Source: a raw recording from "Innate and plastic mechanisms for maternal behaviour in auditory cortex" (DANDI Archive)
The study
Mouse pups away from the nest emit ultrasonic distress calls, and virgin females can learn to retrieve them while co-housed with a mother and litter. The authors imaged calcium in excitatory or inhibitory neurons of the auditory cortex of female mice while playing tones, pup calls and calls morphed in tempo, to ask how much sensitivity to calls is innate and how experience and oxytocin shape it.

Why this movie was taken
It is a baseline recording from mouse NV39 (C57BL/6), a pup-naive virgin, before co-housing; the same mouse was also imaged later. Pup calls with changed intervals between syllables were played. The file label names calls 61f (listed as prototype) and j1a (non-prototype), but sound times are not stored. Two-photon imaging in vivo, one grey panel: a calcium indicator (type not recorded) in excitatory neurons; a cell brightens as calcium rises with firing. 230 frames, about 0.26 s apart, 0 to 58.62 s, from raw frames 489-722 of 820. Running mean of 5 frames (1.3 s), which blurs fast changes; slight smoothing, fixed contrast, no correction of motion or bleaching. Fine flickering grain is photon noise. Scale not recorded; the picture may be rotated or mirrored.

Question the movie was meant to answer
Do excitatory neurons in a pup-naive female's auditory cortex change their calcium signal while tempo-morphed pup calls are played, and which cells?

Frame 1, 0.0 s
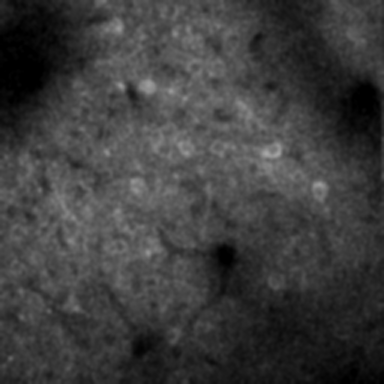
Excitatory neurons of the auditory cortex sit here in a mesh of dendrites and axons, fed by blood vessels. Sound reaches them mainly through the thalamus and from one another; when a neuron spikes, calcium enters through voltage-gated channels and the indicator brightens, then fades over roughly a second as pumps clear it. Local inhibitory neurons, not labelled here, would normally limit which cells fire and for how long. The experiment asks whether the rhythm of pup calls already drives some of these cells in a female with no pup experience.

At this moment no widespread activation is evident. A few somata stand out as rings around dimmer nuclei, as expected when an indicator is largely kept out of the nucleus, while the diffuse glow between them comes from neuropil. One rounder, evenly filled soma beside a small vessel may carry indicator in its nucleus, often a sign of heavy expression, or may be cut near its edge. Vessels exclude the dye: a dark trunk, probably plunging through the plane, gives off thin branches, and larger vessels probably shade the upper corners. Brightness in one frame mixes expression with calcium, so the brightest cells are not necessarily the active ones; only changes can show firing.

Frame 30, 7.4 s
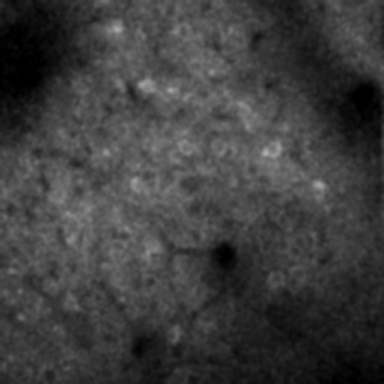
A few excitatory neurons fire briefly and at different times, against weak, broad swells of calcium in the neuropil between them. That diffuse glow rises by about 6% near 1.5 s over most of the field, and again near 5 s, mainly toward the upper vessels. The vessels stay equally dark and the round soma keeps its brightness, so a light or focus change is unlikely. Neuropil pools many axons and dendrites (in visual cortex, PMC5519560), so many fibres are probably slightly active together.

The strongest signals are local. Beside the small upper vessel, opposite the round soma, a compact spot brightens by 1.0 to 1.3 s and stays bright to about 5 s. At 4.4 to 4.9 s a second spot just next to it flares together with a thin process running away from the vessel; both fade by 6.1 to 6.7 s. Being smaller than somata, these are probably dendrites or axon segments, and the process lighting with its spot suggests calcium entry along one neurite, perhaps of a cell whose soma lies out of plane. Near the lower-left vessels a small structure peaks around 2.3 s and is dim again by 4.9 s; another spot at the vessel's edge follows at about 3.1 s.

The round soma's steadiness means no visible firing there. Without sound times, calls and spontaneous firing remain equally possible causes.

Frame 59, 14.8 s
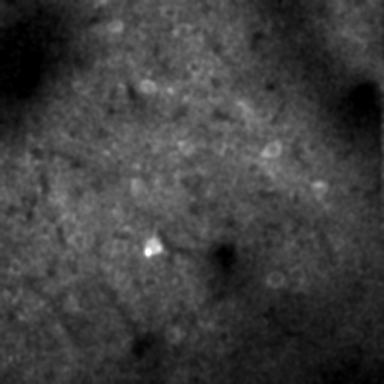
Activity shifts from isolated neurites to a small group of neighbouring cell bodies. A curved neurite near the upper-left vessel lights first (8.4 to 10.0 s) and fades by 11.3 s. Three bodies beyond the trunk's thin branch then brighten in overlapping order: the one nearest the branch begins at about 9.7 s, the middle one follows by 10.2 s and peaks at 11.0 to 11.5 s along with a thin process, and the farthest, the weakest, peaks last at about 11.5 s. Short neurite segments flash farther up at the same time. This overlap could reflect shared input, but chance is possible with so few cells.

As they fade, a different, previously faint neuron beside the trunk's thin branch switches on by about 13.1 s and peaks near 14.1 s. Its triangular soma and dendrite fit a pyramidal cell, probably firing a burst whose spikes carried calcium entry into the dendrite. By 14.8 s the dendrite has dimmed more than the soma, as expected where thin processes clear calcium faster.

The round soma by the upper vessel is still almost evenly filled, unlike the ring-shaped somata, so indicator in its nucleus remains plausible. Most cells stay quiet, and the sound trigger remains unknown.

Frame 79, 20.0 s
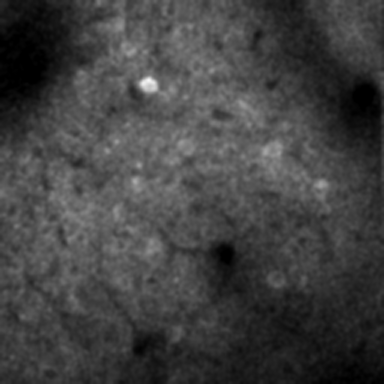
The round soma by the upper vessel now fires, as the triangular neuron recovers. The triangular cell's calcium falls steadily from its 14.1 s peak, halving in a little over a second, and is near its faint resting level by 17.4 to 18.2 s, probably because its burst ended and pumps and exchangers cleared the load. Its neighbours stay quiet, so the burst did not visibly recruit them. A short neurite above and to the side of the round soma flashes at 16.6 to 17.4 s and is gone by 18.2 s.

The round soma is unchanged until 17.9 s, rises by 18.2 s, peaks near 19.2 s and has dimmed only a little by 20.0 s, suggesting a burst or sustained spiking. Its cytoplasm brightens first, as a ring around a dimmer centre at 18.2 to 19.0 s; the centre catches up by 19.5 to 20.0 s. Because the resting cell is evenly filled, the simplest reading is that its nucleus does hold indicator and nuclear calcium lags the cytoplasm, though the tissue shifts very slightly here and could contribute. One cell firing alone fits sparse cortical activity, but a call response cannot be separated from spontaneous activity.

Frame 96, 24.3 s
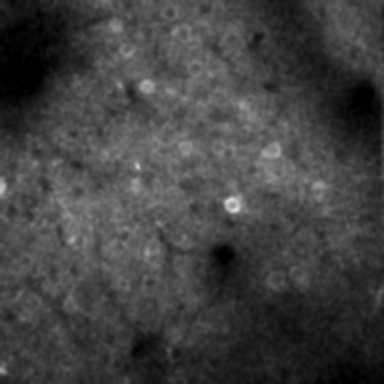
Activity passes through several excitatory neurons in overlapping succession, while neuropil near the upper-left vessel brightens broadly. That diffuse rise reaches about 13% there at 21.5 s but is almost absent on the opposite side of the field, so it probably reflects many fibres active in one part of the cortex. The round soma's calcium falls slowly from 20.0 to 24.3 s and it returns to an evenly filled disc. That is longer than the roughly one-second clearance I first suggested, so a large calcium load, slow indicator or a few continuing spikes probably prolong it.

As it recovers, its neighbour nearer the upper-left vessel peaks around 21.8 s and fades. A compact spot deeper in the field rises from 20.7 s, peaks at 21.8 to 22.3 s and is fading by 23.3 s; it is probably a dendrite crossing the plane. Above the dark trunk two adjoining structures fire in turn: an irregular body lights from 21.8 s and fades after about 23 s, while a ring-shaped soma touching it appears at about 23.3 s and is still climbing at 24.3 s. A cell at the field's edge peaks near 23.6 s and starts to fade.

The cells' staggered onsets argue against one synchronous somatic response, but not against call-driven firing with different delays.

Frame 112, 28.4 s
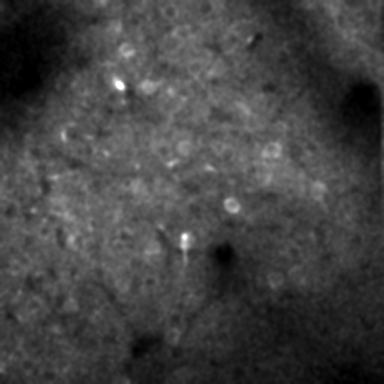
Calcium returns to a place that was active earlier while new sites join, so some neurites fire repeatedly while most of the population stays quiet. The compact spot beside the upper vessel, opposite the round soma, is faint until 26.4 s, very bright by 27.1 s and still bright at 28.4 s. It last lit strongly in the first five seconds, so its source probably fires in separate bursts. Across the trunk's thin branch, a small body and fine process brighten from 26.9 s to 28.4 s. They lie between the triangular neuron and the trunk, and the triangular soma stays at rest, so this is another cell or neurite.

The ring-shaped soma above the trunk dims from 24.8 to 26 s, rises again to its earlier level by 27.4 s, then falls, which fits a second bout of spikes. Its adjoining irregular body has already gone quiet. Two spots farther left light briefly at 25.6 to 26.4 s.

At 28.4 s several short neurite segments appear together, near the upper-left vessel and in mid-field. The thin branch and quiet somata keep their contrast, so focus movement is unlikely to explain this; shared input could light them, or segments may belong to one arbor. Repetition alone does not show call responses.

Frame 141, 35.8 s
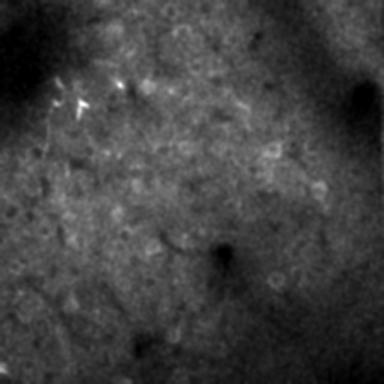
Branched neurites near the upper-left vessel become the main site of calcium entry, while the earlier active cells drop out. A V-shaped segment appears faintly at 33.3 s and is bright from 34.6 to 35.8 s, together with nearby spots and a long thin process. Their shared timing suggests one spiking neuron's arbor, though jointly driven neurites are possible; the compact spot beside the upper vessel also relights at 34.6 to 35.1 s.

Before this, a cluster of neurite segments peaks at about 29 to 29.5 s, including the curved neurite seen at 9 s, while neuropil near the upper-left vessel rises by about 9% and the opposite side does not change. The round soma's neighbour fires again, peaking around 31.0 to 31.5 s and clearing by 34.6 s. The second spot beside the upper vessel returns at 32.3 to 33.3 s with a thin process, like the pairing at 4.9 s, which supports a neurite that fires repeatedly.

The ring-shaped soma above the trunk fades away by about 31 s and returns briefly and weakly at 33.3 s before fading again. The thin branch and quiet somata do not change with it, so this is probably another small calcium rise rather than focus movement. Call-driven firing remains unproven.

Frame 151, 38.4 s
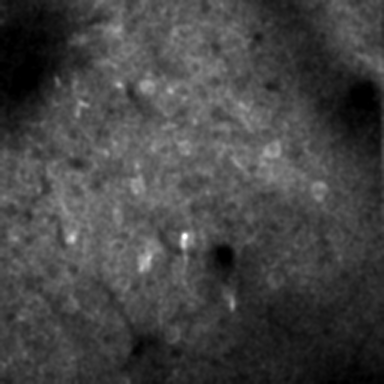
Calcium entry moves from the neurites near the upper-left vessel to structures around the dark trunk. The V-shaped segment stays bright until about 37.1 s, then fades to a dim outline by 38.4 s along with its neighbouring spots and thin process. Their joint decline fits one neuron's arbor clearing calcium after a burst.

Across the trunk's thin branch, a compact body and fine process appear by 37.6 s and climb steeply to 38.4 s. This is the same site that lit at 27 to 28 s, so it fires again about ten seconds later. Over the same interval an elongated body on the far side of the branch brightens, one of the three that fired near 11 s, together with a short tapered segment beyond the trunk; a soma farther out joins by 38.4 s with a process. Meanwhile the neuropil begins to brighten across most of the field.

The vessels and quiet somata keep their contrast through this, so a focus shift is unlikely to create these signals. Near-coincident rises in separated structures and in the neuropil fit shared input reaching a wide area, possibly call-driven, but this recording does not say when sounds were played.

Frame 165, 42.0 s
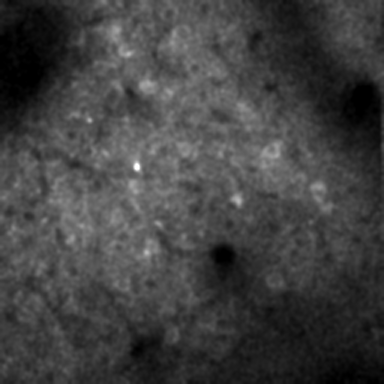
A broad, weak rise of calcium passes through the neuropil and ends, leaving one small structure strongly active. The diffuse glow peaks at about 39.2 s, roughly 5 to 8% up over most of the field, and is gone by 40.7 s. Around that peak the soma farther out, a cell near the field's edge beyond it and the small structure near the lower-left vessels all peak at about 39.2 to 39.5 s and fade over the next one to two seconds. The vessels do not brighten, so many fibres and a few cells were probably driven together.

The compact body, its fine process and the tapered segment across the trunk peak at 38.4 to 38.7 s and are mostly faded by 39.7 s. The compact body fell at a similar pace after its bout at 28 s, and the thin branch does not change, so this fits rapid clearance in a small structure. The elongated body fades more slowly, leaving the triangular neuron faintly visible beside it.

A compact spot, faint at 38.4 s, brightens by 39.7 s, holds, then climbs to very bright at 41.5 to 42.0 s. The soma-like patch just below it does not follow, so the spot is probably a neurite, perhaps receiving repeated bursts. The irregular body above the trunk reappears by 41.5 s and brightens further.

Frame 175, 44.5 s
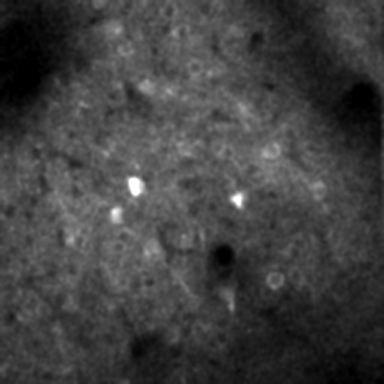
Two neighbouring excitatory somata now fire close together, while the compact spot above them clears. The spot fades from 42.5 s and is almost gone by 43.8 s. The soma just below it barely changes until 43.8 s, then brightens at 44.0 s and is intensely bright at 44.5 s. This separation supports the spot belonging to another cell's neurite. The second soma appears by 42.5 s, dips around 43.5 to 43.8 s, then climbs again with its neighbour, suggesting two bouts of spiking. These are two of the three bodies that brightened together near 11 s, so their coincidence has repeated. That makes shared input or a connection more plausible, though two events do not prove either.

The irregular body above the trunk, which lit at 22 to 23 s, climbs to a strong signal by 43.8 s and stays bright, probably through continued spiking. Near the end a tapered structure beyond the trunk and a long thin process also brighten, and a ring-shaped soma beside the trunk gains a little in its cytoplasm from 44.0 s. The thin branch and other quiet somata do not change, so these are probably modest calcium rises rather than focus movement. Most neurons remain quiet, and the trigger is still unknown.

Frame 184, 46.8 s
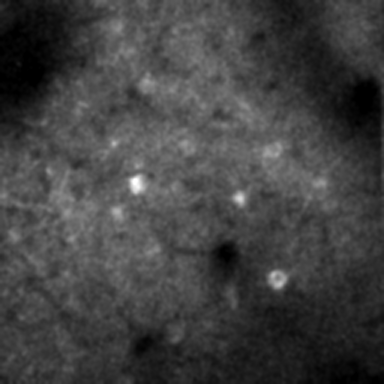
Firing passes from the paired somata to the ring-shaped neuron beside the dark trunk, whose calcium is still rising at 46.8 s. After its small gain at 44 to 45 s this ring slips back by 46.1 s, is clearly brighter by 46.6 s and brightens further in the cytoplasm around its dim nucleus. It was already in view and nearby rings do not brighten with it, so new spiking is more likely than a focus change alone.

The brighter of the two somata holds its strong signal until about 46.1 s and then starts to fade, while its partner and the body above the trunk fade from about 45.3 to 45.6 s. The tapered structure and the long thin process weaken over the same second. The vessel's thin branch keeps its contrast until about 46.3 s, so these early losses probably reflect pumps and exchangers clearing calcium as firing slows. From 46.6 s the branch blurs, so the tissue is starting to move and later dimming is less certain.

The V-shaped segment near the upper-left vessel is bright from 45.1 to 46.3 s and fading by 46.8 s. Its return about ten seconds after its earlier bout suggests the same arbor firing again. Without sound times, neither event can be tied to a call.

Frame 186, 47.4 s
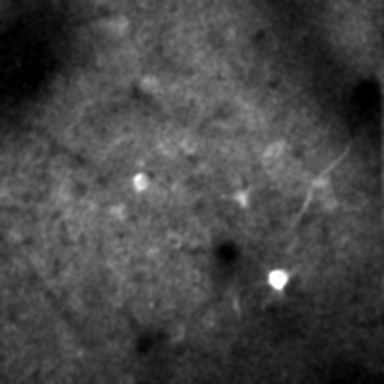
The ring-shaped neuron beside the dark trunk is firing hard, and its calcium is still climbing steeply. Its cytoplasm brightens at 47.1 s, and by 47.4 s the dim nucleus is hidden and short processes at the soma's edge are visible. Such a rise fits a burst or sustained spiking, with calcium probably entering the proximal dendrites too. Display saturation and out-of-focus cytoplasmic light could hide the nucleus, so this need not mean calcium entered it.

A long thin neurite beyond this cell strengthens over the same interval, with a faint stretch pointing back toward the soma. It may be the neuron's own dendrite or axon, but no continuous link is visible. The vessel's thin branch fades meanwhile and the body above the trunk gains short arms while dimming, so a focus shift probably helps reveal the neurite. The soma's rise is too large and too local for that alone. The brighter of the earlier paired somata declines only slowly, and most cells stay quiet.

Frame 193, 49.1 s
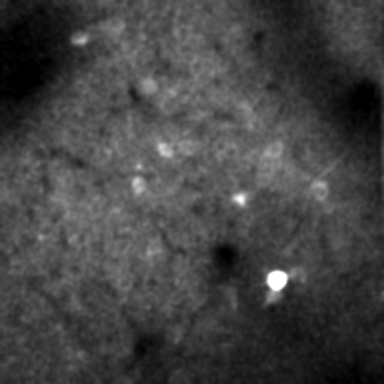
The ring-shaped neuron beside the trunk keeps a very high calcium load, probably through a prolonged burst and slow clearance. Its soma is saturated from 47.6 s onward, so further spiking cannot be read from it. A tapered process at its base broadens and strengthens by 49.1 s, fitting calcium in a proximal dendrite, though a small focus shift could expose more of it.

Another excitatory neuron, next to the still-fading brighter soma of the earlier pair, brightens by 47.6 s, peaks around 48.1 to 48.6 s and starts to decline. This looks like a brief firing episode. A small structure at the edge of the upper-left vessel appears by 48.6 s and is still rising.

The long neurite fades after 48.1 s while a ring-shaped soma emerges beside it and the vessel's thin branch sharpens, so the focal plane probably moved. My suggestion that this neurite belongs to the saturated neuron is now less secure; the newly visible soma is another possible owner.

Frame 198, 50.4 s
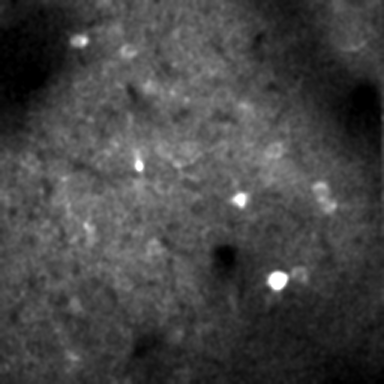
Calcium rises again in the compact neurite above the earlier paired somata. The spot climbs from faint at 49.1 s to very bright by 49.9 s, and a short process above it joins by 50.4 s. This probably reflects another burst of spikes in the neurite seen near 40 s. The soma just below fades over the same second, again favouring separate cells, though a tilted dendrite and its own soma alternating in focus could look similar.

The body above the trunk brightens again and holds, suggesting renewed spiking, and the structure at the upper-left vessel's edge stays strong. The saturated neuron remains too bright to read, but its basal process nearly disappears, through faster clearance in the dendrite or loss of focus.

The round soma's neighbour near that vessel brightens again as a ring; it fired at 21.8 and 31 s, so another bout is likely. A second soma beside the newly visible ring and a thin branched neurite also emerge. The vessel's thin branch is visible again after the movement at 47 to 48.5 s but less sharply than before, so the plane has probably not returned exactly. First appearances here are therefore weaker evidence of firing than repeats by known cells.

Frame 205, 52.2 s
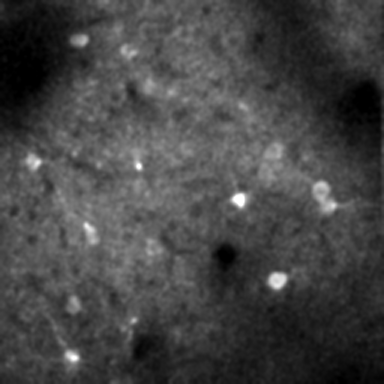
The ring-shaped neuron beside the trunk is now clearing its calcium: from 51.2 s its signal falls out of saturation and the dimmer nucleus reappears. This supports glare or saturation, rather than lasting nuclear calcium, as the reason the nucleus vanished. The compact neurite above the earlier paired somata also shrinks and dims from about 51.2 s, while the body above the trunk stays bright.

Calcium now rises in a cluster of other excitatory neurons. A cell near the lower-left vessels climbs strongly by 51.7 s with its long, thin process, probably a pyramidal soma and dendrite sharing a burst, and the spot at the lower vessel's edge that lit near 3 s flares again at 51.2 to 52 s. A soma at the field's near edge also appears by then, and an elongated one between them strengthens. Of two adjoining cells far beyond the trunk, one brightens with its process by 51.2 s, while its partner becomes a bright ring only by 52.2 s.

The number of active sites roughly doubles between 49.5 and 52 s. The thin branch and the field's position are nearly steady across these onsets, so focus movement does not readily explain the clustering. A shared drive, whether call-related or a change of state, is a good candidate but remains unproven.

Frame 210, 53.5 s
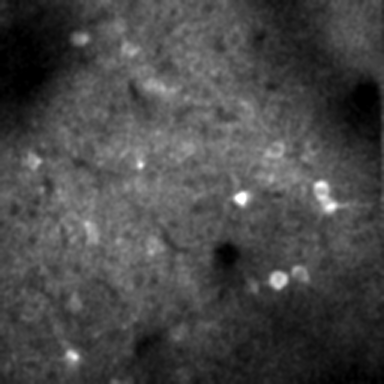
Calcium climbs further in the two adjoining excitatory neurons far beyond the trunk, as the surrounding neuropil also brightens. The ring-shaped cell brightens by 52.5 s. Its partner and that cell's process rise more gradually to 53.5 s, so calcium is probably entering soma and neurite together during continued spiking. Their outlines hardly change, favouring activity over a focus shift. Shared input or coupling could align them, but light spilling between touching cells blurs their separate timing. The diffuse glow rises by several per cent from 51.7 s, most around the trunk and these cells, suggesting that many fibres there are active too.

The ring-shaped neuron beside the trunk keeps clearing slowly. Next to it, a soma emerges from a faint arc after 52.5 s to a clear partial ring by 53.5 s. The vessel's thin branch and another ring sharpen then, so this may be focus movement rather than recruitment.

The body above the trunk stays saturated, hiding any further change. Among the lower-left cells that lit around 51.7 s, long processes fade while one soma remains bright, consistent with faster dendritic clearance, though loss of focus could contribute.

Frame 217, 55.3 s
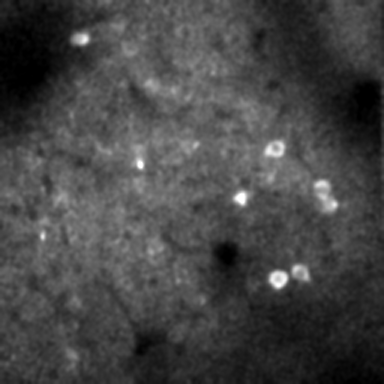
Calcium rises in an excitatory neuron near the two adjoining cells, which are starting to recover. This neuron is a faint ring until 54.5 s, then climbs to a bright cytoplasmic ring around a dim nucleus by 55.3 s. It was already outlined and keeps its place, so new spiking is likely. The adjoining cells dim after about 54.0 s and their thin process weakens, consistent with firing slowing and calcium being cleared.

The ring-shaped neuron beside the trunk stops clearing at 53.5 s and brightens to 54.5 s, probably with renewed spikes. Its neighbour also strengthens even as the vessel's thin branch softens, so my focus explanation for that neighbour's appearance is less convincing. The compact neurite above the earlier paired somata brightens a second time, and the structure at the upper-left vessel's edge rises from 54.0 s, while the lower-left soma fades to near background.

These renewed rises coincide with the neuropil's highest level in the recording, reached at 53.8 to 54.5 s and falling by 55.3 s. The branch and the field's position are almost constant until about 54.8 s, so this looks more like a shared increase in drive than a focus effect. What supplied that drive cannot be read from the movie.

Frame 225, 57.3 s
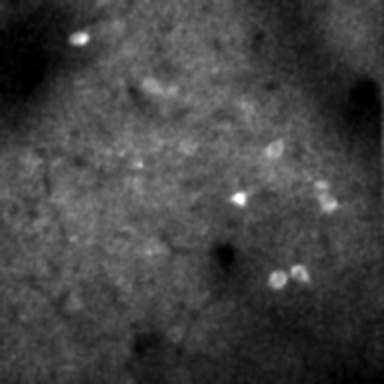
Most of the active excitatory neurons are now clearing calcium, but on separate schedules. The neuron near the adjoining pair, still bright at 55.8 s, falls to a dim ring by about 56.6 s, fitting a short firing episode. In the pair, one cell fades steadily while its partner brightens slightly at about 56.1 to 56.6 s before dimming, so the partner probably spiked again. This difference weakens the case for lasting shared drive or coupling.

Beside the trunk, the ring-shaped neuron holds until about 56.1 s and then loses signal through 57.3 s, while its neighbour peaks around 56.1 s and declines less. That neighbour's later peak supports activity of its own rather than focus movement alone. The structure at the upper-left vessel's edge goes against the trend, brightening from 55.5 s to its highest level at about 57.1 s. The body above the trunk keeps a saturated core, and the neuropil returns close to its usual level.

Near the small upper vessel, the round soma's area becomes slightly brighter by 57.1 s. Fine detail blurs and the field shifts sideways then, so this may be movement, which could also exaggerate the late fading elsewhere.

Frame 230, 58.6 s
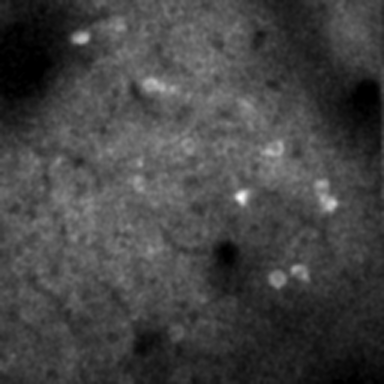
The active excitatory neurons near the dark trunk keep clearing calcium, and no cell clearly begins a new burst. The ring-shaped neuron beside the trunk dims steadily through 58.6 s and its neighbour fades more slowly, as pumps and exchangers probably remove calcium after firing. The structure at the upper-left vessel's edge also weakens. The body above the trunk keeps a bright core, though its outline shrinks slightly.

The vessel's thin branch blurs from 57.9 to 58.4 s and sharpens at 58.6 s as the field moves again, and several faint cells gain clearer outlines with it. The round soma brightens slightly but stays almost evenly filled. Movement rather than recruitment best explains these last changes.

Over the minute, this pup-naive cortex shows sparse, staggered and sometimes repeated firing in individual cells. Beneath it, the neuropil brightens weakly over broad areas several times, most strongly near 39 and 54 s, so activity is not confined to isolated cells. Without sound times, call-driven and spontaneous activity cannot be separated.

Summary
In the auditory cortex, excitatory neurons integrate thalamic and local input. Spikes open calcium channels, the indicator brightens, and pumps and exchangers then clear the load. Individual cells here fire sparsely and at staggered times. Until about 10 s activity is mostly brief flashes in small neurites. Single somata follow: a triangular neuron at 13 to 15 s and the round, probably nucleus-filled soma at 18.2 to 20.0 s. Some sites light repeatedly, including a V-shaped neurite (35 and 45 s), a compact body across the trunk's thin branch (28 and 38 s) and two neighbouring somata (11 and 45 s). From 44 s, larger somatic signals dominate. The ring-shaped neuron beside the dark trunk climbs from 46.6 s, saturates by 47.6 s and clears from 51.2 s. A cluster of cells joins at 50 to 55 s. By 58.6 s most are clearing, although a body above the trunk remains bright. Beneath these events the neuropil brightens weakly over broad areas, notably near 21, 39 and 54 s. Most neurons never visibly respond. The focal plane is nearly stable until 46.5 s; the tissue then moves, and the plane does not return exactly.

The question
Partly. Some excitatory neurons clearly change their calcium signal in this pup-naive female. The best cases stay in place while brightening: the round soma (18.2 to 20.0 s), the brighter cell of the neighbouring pair (44.0 to 44.5 s), the ring-shaped neuron beside the trunk (from 46.6 s, lasting well beyond the movement) and the cell near the adjoining pair (54.5 to 55.3 s). Diffuse neuropil rises suggest that many fibres are also active together at times. The movie cannot show that calls caused any of this or that tempo mattered, because sound times are missing and the events follow no clear regular rhythm. Staggered onsets exclude neither call-driven nor spontaneous firing, and averaging blurs latencies.

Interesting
1. Neuropil swells of about 4 to 11% recur over parts or most of the field while vessels stay dark, and before 46.5 s they tend to coincide with more active sites. Shared thalamic or cortical input, calls or brain state could drive them. In visual cortex, neuropil activity is coherent over at least 200 micrometres and depends on brain state (PMC5519560). The swells are fairly certain except the one at 47.6 s, which overlaps the movement; their cause is not. Sound-aligned averages with silent trials would test it.

2. After the tissue movement at 47 to 48.5 s, active sites rise from about 6 to 15 by 54 s, clustering more than shuffled timing predicts. The movement may mark a body twitch and rising arousal, which in mice go together (PMC13326863), but strong firing had already begun at 44 s and the changed plane reveals other structures. Confidence is low to moderate. In another baseline recording of this mouse, a similar shift was not followed at once by more activity. Motion-corrected volumes with pupil and locomotion tracking would test it.

3. Recovery differs: several transients fade in about a second, whereas the ring-shaped neuron stays elevated for over ten seconds, with a second rise at 54 s, and the body above the trunk stays bright from 43 to 58.6 s. Repeated spiking, weak calcium buffering or extrusion, or unusual expression could explain this. The persistence is fairly certain, its cause is not. Targeted patch recording during imaging would separate spikes from clearance.

